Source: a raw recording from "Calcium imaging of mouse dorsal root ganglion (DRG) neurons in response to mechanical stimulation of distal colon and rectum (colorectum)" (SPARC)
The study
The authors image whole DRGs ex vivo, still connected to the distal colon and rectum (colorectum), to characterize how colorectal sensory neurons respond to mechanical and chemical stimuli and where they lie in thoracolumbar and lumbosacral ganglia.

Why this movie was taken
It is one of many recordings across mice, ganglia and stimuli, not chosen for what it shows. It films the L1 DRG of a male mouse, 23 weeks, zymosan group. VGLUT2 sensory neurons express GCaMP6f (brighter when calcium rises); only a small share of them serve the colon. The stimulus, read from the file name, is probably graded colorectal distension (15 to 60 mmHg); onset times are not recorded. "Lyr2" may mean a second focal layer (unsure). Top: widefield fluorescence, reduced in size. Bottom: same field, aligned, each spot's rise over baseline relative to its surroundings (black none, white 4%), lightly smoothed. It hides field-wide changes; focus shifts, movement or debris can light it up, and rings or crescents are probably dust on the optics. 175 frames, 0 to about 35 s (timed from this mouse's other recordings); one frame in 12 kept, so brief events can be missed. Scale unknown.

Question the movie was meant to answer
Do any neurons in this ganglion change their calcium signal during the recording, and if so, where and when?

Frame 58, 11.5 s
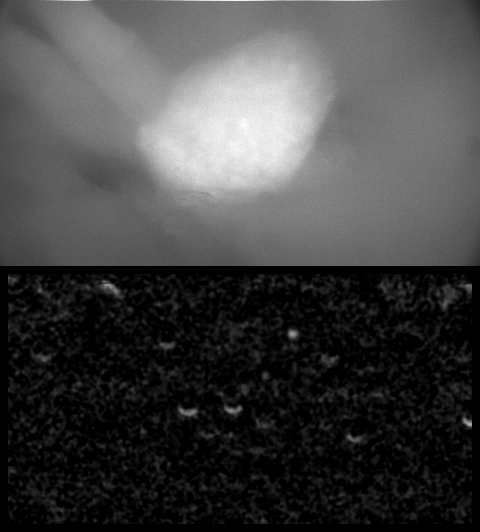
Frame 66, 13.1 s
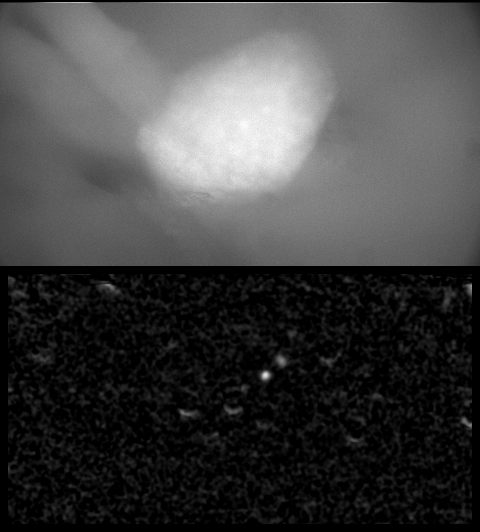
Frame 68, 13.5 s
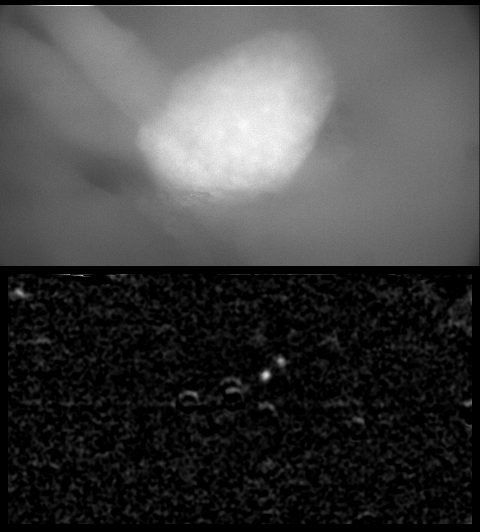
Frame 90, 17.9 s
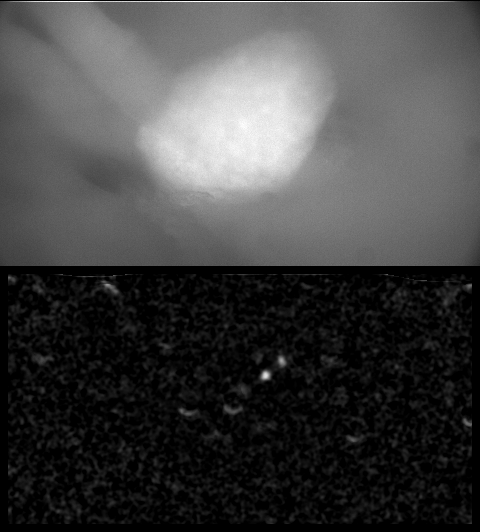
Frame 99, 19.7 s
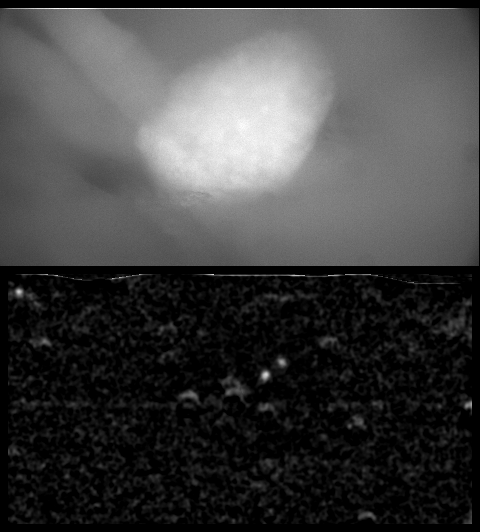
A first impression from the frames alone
Two neighbouring neurons switch on within about 2 s of each other and keep calcium raised for more than 20 s. The frames show neither spot at rest position at 0.0 s. One soma climbs from about 10.7 s and its neighbour mostly from 11.9 s, and both are still present at the same rest position at 35.0 s. They outlast four movements and the intervals between them, so a motion artefact is unlikely. GCaMP6f normally falls within seconds once spiking stops, so continued firing or slowed calcium clearance is inferred. The onset spans the end of the first held shift and its release, and the signal does not stop after the last shift, so an ordinary stimulus-locked response fits poorly. Tonic ectopic discharge in a zymosan-group animal, a release or after-discharge response, a self-sustaining calcium plateau, or coupling through satellite glia are all possible. An earlier check found the softer cell also active in a mucosal shear recording, which favours ongoing activity in that cell.

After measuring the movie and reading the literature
Two ganglion neurons stay bright, usually not together
Two nerve cells in one mouse ganglion brightened within about a second of each other and stayed bright for more than 20 seconds, but in four of five other recordings one was bright without the other, so this looks more like ordinary ongoing activity with a close coincidence than a linked switch.

A lasting calcium rise in two nearby sensory neurons could mean abnormal discharge, coupling, or an after-effect of stretching the bowel. What would separate these (full-rate traces, an unstimulated recording, an uninflamed animal, channel or junction block) is not available, so cause and mechanism are untested.

The rise is real in both cells. They are flat for 33 frames, step up by 2.9% and 2.35%, and stay up in four of four windows at rest position; none of 80 control sites does this. Local averaging does not create it: the step survives three ROI sizes and appears in unsubtracted brightness, while the surrounding ring hardly changes. Bright spots in the ratio panel agree with the upper, fluorescence panel. Keeping one frame in twelve does limit what can be said: it hides single spikes and blurs onset order below about 0.2 s.

'Adjacent' is not supported. In a recording where A is in focus it is under 4 pixels wide, and the two centres are about 21 pixels apart. Two other neurons were active earlier in this movie.

Four movements of rising size match the paper's four pressure steps. A begins late in step one and B shortly after its release; neither rises again at the three stronger steps.

In five other recordings of this ganglion the pair switched on together in none, and one cell was raised without the other in four, each above all 80 control sites. In the fifth neither was active. A rose three times in Lyr1_2d, once before any step; B stepped up in mid-step in Lyr1_4d. A fixed link is therefore ruled out in these data, and a constant stimulus phase is not seen in five onsets.

Evidence against my reading: the half-rises are only about 0.3 s apart. Chance gives a gap of two frames or less in 2.9% of cases for this pair, or 16% for any pair among four active cells, and two of five onsets fall just after a step edge. Occasional coupling or a partial stimulus effect is therefore still possible. B's flat plateau and slow fall also leave a non-spiking plateau open.

I favour independent bouts of ongoing activity at about 70%. Continued firing is inferred from sensor recovery of 1-2 s in these somata. The claim covers two neurons in one mouse.

The source paper's text does not mention such activity. The nearest paper opened, PMC11017743, already shows spontaneous calcium activity in ganglia of inflamed mice. What remains is a small new example, and a caution that cells active without a fixed relation to the stimulus could be miscounted as responders.

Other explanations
1) Movement, focus, dust or projection artefact: ~1%. Against: 0 of 80 controls in the main movie; stable centre at rest; raw brightness rises.
2) Coupling or shared local drive (glia, gap junctions, cluster firing): ~8%. For: ~0.3 s half-rise gap, chance 2.9% for the pair. Against: one cell raised alone in 4 of 5 other movies. Occasional coupling is not excluded.
3) Distension, release or after-discharge response: ~13%. For: both onsets lie near the end of step 1, and A's f83 rise in Lyr1_2d is ~4 frames after step 2 starts. Against: no new rise at the three larger steps here; A rises at f7 before any step in Lyr1_2d; neither responds in Lyr1_5d. Too few onsets for a statistical test.
4) Non-spiking calcium plateau or slow clearance: ~8%. For: B's plateau is as flat as controls, and it falls slowly in Lyr2_3s (tau ~6 s). Against, for A only: it falls with tau 1.8-2.9 s in Lyr1_2d, although 4.4 s in Lyr1_3s. For B it remains open.

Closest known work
Nearest: PMC11017743 (opened): spontaneous calcium activity in L4 DRG neurons of mice with paw inflammation, GCaMP6s in vivo, silenced by nerve lidocaine. Same: ongoing DRG activity in an inflammation model. Different: tissue, sensor, ex vivo. Left as new: only that two L1 neurons in a colorectal preparation show bouts of over 20 s, one mouse, no uninflamed control.
PMC6513768 (opened): same laboratory and sensor; gives sensor recovery and accumulation; evoked responses in the passages read.
PMC12140901 (opened): cluster firing of adjacent DRG neurons after nerve injury; poke-evoked clusters average 10-21 neurons, here two spaced cells.
PMC8776619 (cluster firing): not openable. PMC4602093 (glia in GI pain): abstract only.

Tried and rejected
Field-wide focus or position step (80 controls per comparison). Lyr1_2d as the second plane of the same event: its movements and A's trace follow another time course, so it is a separate recording. A fixed link between A and B. My first draft gave chance only for a 6-frame gap; the measured half-rise gap is tighter and the figure is now given. Weak items kept as weak: Lyr2_3s B end rise +1.0% (control max 0.6%); Lyr1_3s A tail +1.5% (control max 1.35%). Lyr1_7d, S1 and L6 movies not opened; the last two are other mice and cannot test these cells.

